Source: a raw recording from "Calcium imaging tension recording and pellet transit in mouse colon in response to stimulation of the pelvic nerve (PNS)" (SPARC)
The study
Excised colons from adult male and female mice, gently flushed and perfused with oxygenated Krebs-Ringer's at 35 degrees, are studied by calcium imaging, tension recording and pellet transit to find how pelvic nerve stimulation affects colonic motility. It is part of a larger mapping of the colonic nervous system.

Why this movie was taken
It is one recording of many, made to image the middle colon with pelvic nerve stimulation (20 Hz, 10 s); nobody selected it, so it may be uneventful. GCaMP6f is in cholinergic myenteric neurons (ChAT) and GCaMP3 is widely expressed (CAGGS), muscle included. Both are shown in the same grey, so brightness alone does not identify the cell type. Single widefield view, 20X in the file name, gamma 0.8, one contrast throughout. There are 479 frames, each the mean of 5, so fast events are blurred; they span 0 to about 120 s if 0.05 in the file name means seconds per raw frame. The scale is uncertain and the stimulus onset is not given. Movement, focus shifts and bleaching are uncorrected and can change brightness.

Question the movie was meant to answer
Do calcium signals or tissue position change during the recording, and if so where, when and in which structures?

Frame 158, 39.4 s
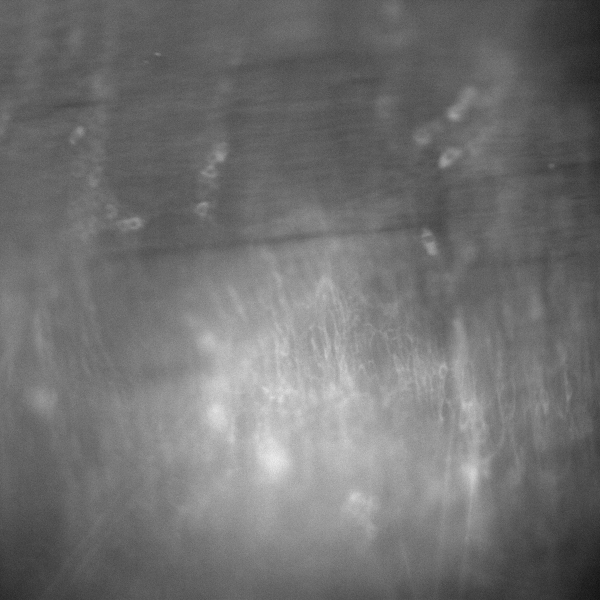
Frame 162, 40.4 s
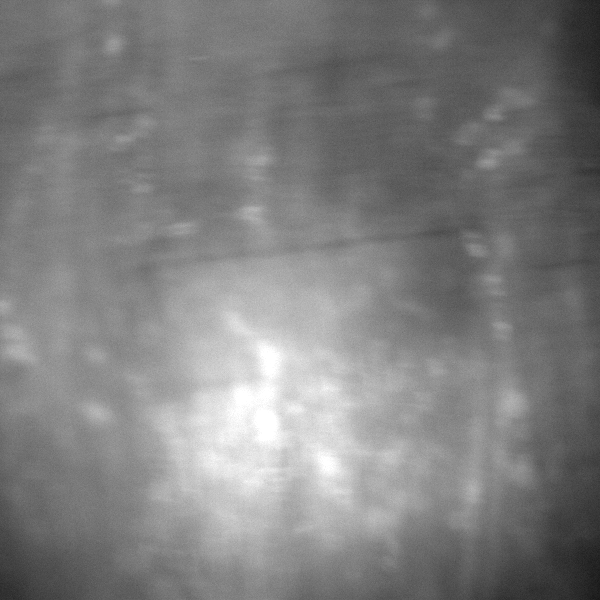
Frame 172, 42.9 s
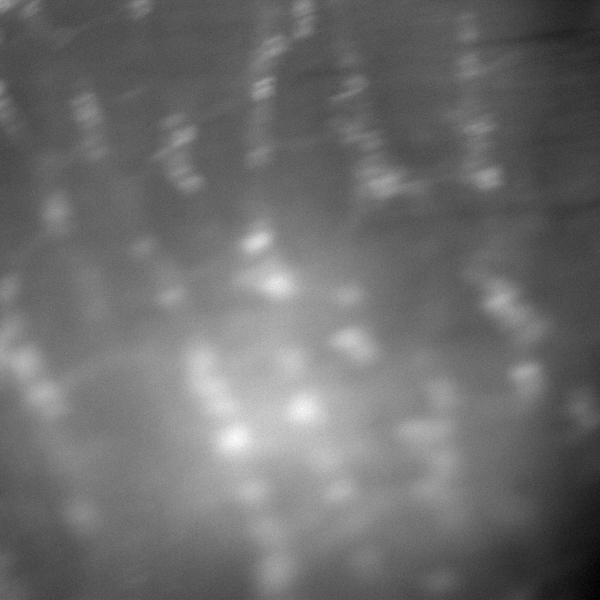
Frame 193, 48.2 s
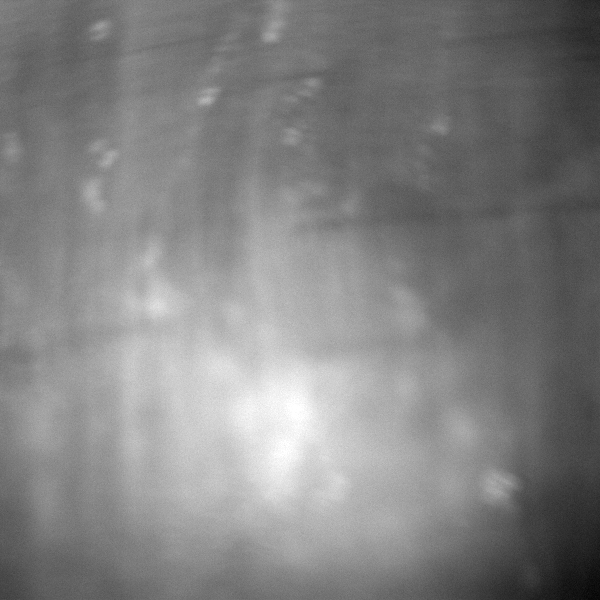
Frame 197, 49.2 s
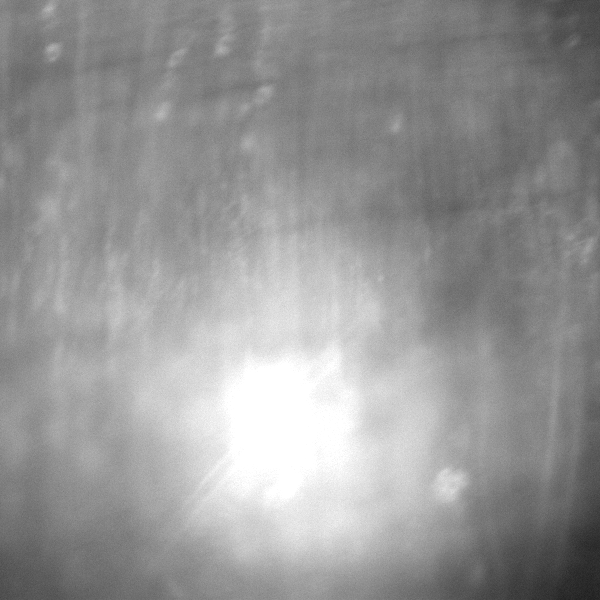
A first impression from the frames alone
The wall moves and the muscle glow beats seconds before most local cholinergic neurons light up. Frames: the patch slides from about 33 s and the glow beats from about 34.4 s. At 37.7 s some ring-shaped neurons at the left are in focus but still faint. A few cells light at 38.4-39.4 s, and every upper ganglion is bright by 44.4-44.9 s. Inference: neurons in this patch may be recruited late, by drive spreading along the colon or by stretch, so they may not have started the movement. Known: enteric neurons can respond to stretch and to ascending or descending input. Caveat: most ganglia are blurred at 34-37 s, so early firing could be missed, and the sensor reports calcium in only some neurons.

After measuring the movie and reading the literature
Colon slides first; some resolved neurons light later
In one movie of a mouse colon meant to receive pelvic nerve stimulation, the patch slid sideways and its glow began to pulse about 5 seconds before a few clearly resolved nerve cells brightened, an order already published by what appears to be the same laboratory, although other nerve cells were bright earlier and the movie cannot say what drove the movement.

What the movie cannot show comes first. It has no stimulus stamp, paralysed control, tension trace or matched second recording, so the cause of the movement, and whether stretch recruits neurons, are untested. Nor does it show that most neurons fire late. Of 56 spots followed in the upper field, 22 rose at 38-40 s, 32 did not change and 2 were already bright; 3 of the 22 were also bright at baseline, and some rises accompany sharper focus. A cluster entering at the right was bright though blurred by 35.9-36.4 s, and a lower chain by 34.9-36.2 s.

A narrower order of events is secure. After hand-correcting a jump that automatic registration missed, the patch starts to slide at 32.9-33.4 s, moves about 240 px and reverses at about 39.4 s. Whole-field beats begin at 34.1-34.6 s and occur only within the event; their rate may be aliased. Two cells of the hook ganglion, resolved and faint at 37.7-38.2 s, more than double their contrast by 38.7 s while neighbouring rings do not brighten. The lag is about 4 s from the beats and 5 s from the slide. Quarter-second averaging cannot create that. Moderate blur would not have hidden a lit pair at 34.4-36.4 s, but strong blur could, and values at 33-34.1 s are indecisive. Three of three upper ganglia measured rise later, with half-rise at 41.7-42.7 s, in blurred frames.

The nearest paper I opened, PMC11937701, gives an ordinary account. It is apparently from the same laboratory and delivers the nerve stimulus at 30 s. An initial pull comes first, then local contraction, with early cholinergic cells near contraction onset and middle cells 3.7 s after. If the reversal marks local contraction, which is inference, the pair rises 1 s before it and the ganglia reach half-rise 2.3-3.3 s after. These cells are late for the first movement but on time for the local contraction.

Two results do not fit neatly. Published stimulation excites early neurons within 1 s, yet 0 of 45 spots passed the rise test before the slide. And beats precede the reversal by about 5 s, although published circular muscle activity starts with local contraction; longitudinal muscle or distant drive could explain this. Stretch is possible but not required, as 73% of neurons in that paper still responded with contraction nearly abolished.

The first reader's caveat about blur was right. Local neurons may still have helped to start the movement. What remains new is one event and two well-resolved cells; the general pattern is known.

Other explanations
(1) Blur hides earlier firing. Against for the pair at 34.4-36.4 s: a lit pair blurred by sigma up to 4 px would read 15 or more, and 5.7-10.2 was measured. Not excluded with stronger blur, or at 33-34.1 s. 35% that some upper-ganglion firing was missed.
(2) Apparent rise from sharpening focus. Against for the pair: resolved before, with unchanged neighbours. Likely for part of the 22 of 56, mainly upper right. 5% for the pair, 50% for some other spots.
(3) Muscle glow or uneven lighting added to cells. Values are flat-field-corrected local contrasts and the dark-background contrast stayed at 4.0-4.8 over frames 151-158. 5% for the pair; possible for the lower chain.
(4) Stretch recruits the neurons. They light after a 240-px slide; but the slide is mostly done by 36.2 s, and in PMC11937701 73% still responded after 5 min nifedipine with contraction nearly abolished. Not separable here; 20%.
(5) Local neurons helped to start the movement. Not excluded: the lower chain is bright by 34.9-36.2 s, the upper-right cluster was outside the field, and short firing could be blurred. 35%.
(6) Camera or lamp flicker makes the beats. Confined to 34-58 s and absent from the nNOS movie. 3%.

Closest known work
Nearest: PMC11937701 (opened). Same: middle colon, these reporters, 20 Hz 10 s PNS, movement before local contraction, cholinergic cells with early and middle onsets, about 1.9-Hz oscillations. Differs: a PNS-locked early subset within 1 s, not detected here; its combined muscle-and-neuron example is a spontaneous contraction. What is left as new is small: under PNS, in one movie, beats begin about 4 s before a resolved pair of local neurons lights.
PMC4639702 (opened): spontaneous motor complex with a cluster of myenteric cells active about 10 s after contraction onset, so late firing is known. Differs: sensor and stimuli, no PNS.
PMC8355373 (opened): junction potentials in distal colon synchronous with proximal colon long before contraction arrives, a possible source of early beats. Differs: muscle electrophysiology, no single-neuron calcium.
PMC7418536 (abstract only): about 2-Hz coordinated myenteric firing.
PMC3388088 (abstract only): mechanosensitive myenteric neurons.

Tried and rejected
Uncorrected registration lost the 33-34 s jump, fixed by hand. A single-seed tracker merged two cells and failed back in time; replaced by fixed boxes with within-ganglion controls. A first count at 30-33 s (28 up, 5 down of 55) was biased by drift and by choosing spots from later frames; re-registered, it became 0 up and 0 down of 45. The early bright column cell as a new responder: rejected. The chain threshold gave 42.7 s only because its baseline was noisy, so it is not used as an onset. My earlier wording "most local neurons light later" was dropped after the 56-spot count.
AVERAGING: each frame is a mean of 5, about 0.25 s, so it cannot by itself make a 4-5 s lag. It can hide brief firing, alias the beat rate and smear cells during the fast slide. Out-of-focus light in one widefield plane could affect onsets; a check tests blur only for the pair.
NOT RUN, because the data do not exist here: raw 20-Hz frames, stimulus time stamp, paralysed tissue, tension, a matched second movie.

